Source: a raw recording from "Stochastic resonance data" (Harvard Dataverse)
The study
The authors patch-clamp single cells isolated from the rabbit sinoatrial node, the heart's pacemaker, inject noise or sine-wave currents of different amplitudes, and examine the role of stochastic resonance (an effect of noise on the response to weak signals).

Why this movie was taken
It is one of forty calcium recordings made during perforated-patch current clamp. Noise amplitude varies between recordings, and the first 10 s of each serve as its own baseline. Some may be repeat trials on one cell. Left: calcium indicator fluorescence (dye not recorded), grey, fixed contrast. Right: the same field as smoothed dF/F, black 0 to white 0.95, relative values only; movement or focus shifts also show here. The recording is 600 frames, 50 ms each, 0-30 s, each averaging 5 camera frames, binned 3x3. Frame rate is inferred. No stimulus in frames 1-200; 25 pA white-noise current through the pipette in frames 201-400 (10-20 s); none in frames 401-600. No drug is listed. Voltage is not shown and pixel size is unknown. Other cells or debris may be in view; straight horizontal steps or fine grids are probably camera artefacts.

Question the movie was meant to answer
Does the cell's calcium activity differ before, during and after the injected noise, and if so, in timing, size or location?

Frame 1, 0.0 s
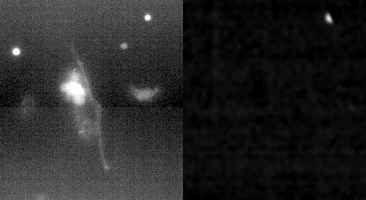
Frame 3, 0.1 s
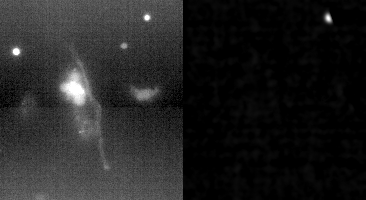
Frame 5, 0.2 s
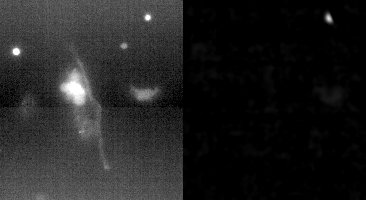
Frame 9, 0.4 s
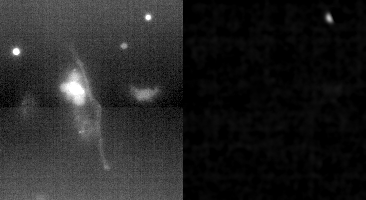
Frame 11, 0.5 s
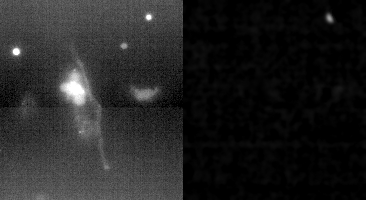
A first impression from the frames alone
A silent cell becomes a steady beater and stays one for 10 s after the noise stops. Seen: no whole-cell transient in the 10 s baseline, a first beat about 0.6 s into the noise, continuous beating from about 12.3-13 s, and no step in the beat train when current stops at 20 s. Known: dormant node cells can sit near threshold, and excitable models can hold both a quiet and a beating state. Inference: the noise may have switched the cell between two states rather than driving each beat. The first beat alone did not hold the rhythm, because a pause of about 1.7 s followed, so the switch may need several close beats. Spontaneous onset remains open, since what appears to be the same cell fired without noise in recording 593.

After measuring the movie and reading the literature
Silent heart pacemaker cell keeps beating after noise
One rabbit pacemaker cell, silent for 10 s, gave its first calcium beat about half a second after a noisy current began, then beat steadily until the recording ended 10 s after the current stopped; 33 of its last 34 beats began as local calcium releases, but its first two did not, and one recording cannot show that the noise caused the change.

Three limits come first. Voltage, current and store content were not available, so cause and mechanism are untested. Persistence occurs in 1 of the 2 opened recordings with a post-noise window. And the headline is already in the source paper.

The observation itself holds. In recording 576 the cell gives 0 beats in 10 s, fires 0.54 s into the noise, pauses, and then beats to the end: 36 beats, with no step at 20 s. The rhythm slows gradually from 0.480 to 0.527 s. Flat debris and the raw panel rule out scaling or movement. Frame averaging could hide brief details but cannot create this.

How the beats start changes. Pacemaker cells normally lead into a beat with local calcium release from internal stores (established knowledge). In 2 of 2 first beats no local lead is visible; in 33 of 34 later beats one is, and this survives different cut-offs. No local release was detected before the first beat, in a test that recovers 92% of injected events a quarter of a beat high but only 13% of those half that size. Small ones may have been present.

Recording 575 is a partial companion: silent, one beat, then local events that are rare before the beat and frequent after it, with no rhythm. It fits the idea that one beat can awaken release without sustaining firing.

Several results count against my reading. The raised calcium floor, which I first took as a sign of loading, disappears at matched delay after each beat and is withdrawn. A beat before noise in 611 also has little local lead, so near-synchrony may simply mark a beat after a long rest. Only half a second of noise preceded the first beat in 576, so noise itself may have recruited the releases, as the paper reports in five cells. Guinea pig dormant cells are not short of store calcium. Finally, 593 is very probably the same cell (image match 0.90): it beats without noise and less during weaker noise, so spontaneous onset is a serious rival (0.25).

My best explanation, 0.50, remains that current set off the first beats and the awakened pacemaker continued alone. A true two-state switch is not shown.

The paper (PMC13174630) states that some dormant cells continued firing after noise removal, calls it memory, cites Figures 2H and S10, and suggests store loading. What remains is the change in how beats start, seen in one cell. The deposited voltage trace is the first check, then sham trials and blocked store uptake.

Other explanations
1. Spontaneous change of mode that happened to start near noise onset, about 0.25. For: 593 is very probably the same cell (image match r=0.90 at the expected 2/3 scale, against 0.26-0.43 for other movies). It gave 10 events without noise and 2 during 12.5 pA noise, so it changes mode by itself or is slowed by noise. Against: nothing in 10 s, first beat 0.54 s after onset, small uniform bump at 10.13 s.
2. Patch leak or current offset persisting after 20 s, about 0.10. Voltage not available. The paper says the noise is zero-mean, which does not exclude leak.
3. True membrane bistability, calcium release only following, about 0.14. Cannot be separated here.
4. Artefact of focus, movement, scaling or frame repeats, about 0.01.
A repeated noise waveform triggering beats 1-2: 575 has events above 6 SD at 10.63 and 12.38 s, the same frames as those beats (chance 0.002-0.03, post hoc), but 575-611 agreement is not convincing. Suggestive only.

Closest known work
Nearest: PMC13174630 (opened): reports awakening by noise, persistence after it and a store-loading idea. Left over: in one cell, the change from beats without a visible local lead (2 of 2) to beats with one (33 of 34), and in a second cell local releases appearing after one beat without a rhythm. I did not find these in the text read; the supplement was not seen.
PMC8063038 (opened at passages): guinea pig dormant cells awakened by beta-agonist or cAMP; local releases grow and synchronise before firing, and reverse on washout. Same: release linked to start of firing. Differs: drug, and order opposite to that seen here. Comparable store content in dormant and firing cells goes against simple loading.
PMC3403383 (opened, abstract): cites noise-induced on-off switching in squid axon. Same: switching by noise. Differs: neuron.
Not opened (search openings only): PMC8997967, PMC9780451, PMC3695077.

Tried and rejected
Raised calcium floor as a sign of loading: withdrawn, incomplete decay explains it. Motion as the source of 575 local events: the only registration jump detected is at 12.3 s, the beat itself, and removing events near it leaves the counts from 12.8 s unchanged, but brightness steps are visible in the 575 trace and may add events. Step at 20 s: none. Shared noise waveform in all movies: not established. Same-cell check 576-593: match r=0.90. Literature on bistable pacemaker cells: no direct match found in open papers.
Image processing: averaging 5 camera frames, possible temporal filtering by depositors and about 100 ms effective resolution could hide a local lead shorter than that in beats 1-2, or smear timing; spreads under 0.05 s are interpolated between frames. It cannot create the silence, the 36 beats or their persistence. Local measurements used the raw left panel, with display gamma inverted, not dF/F.

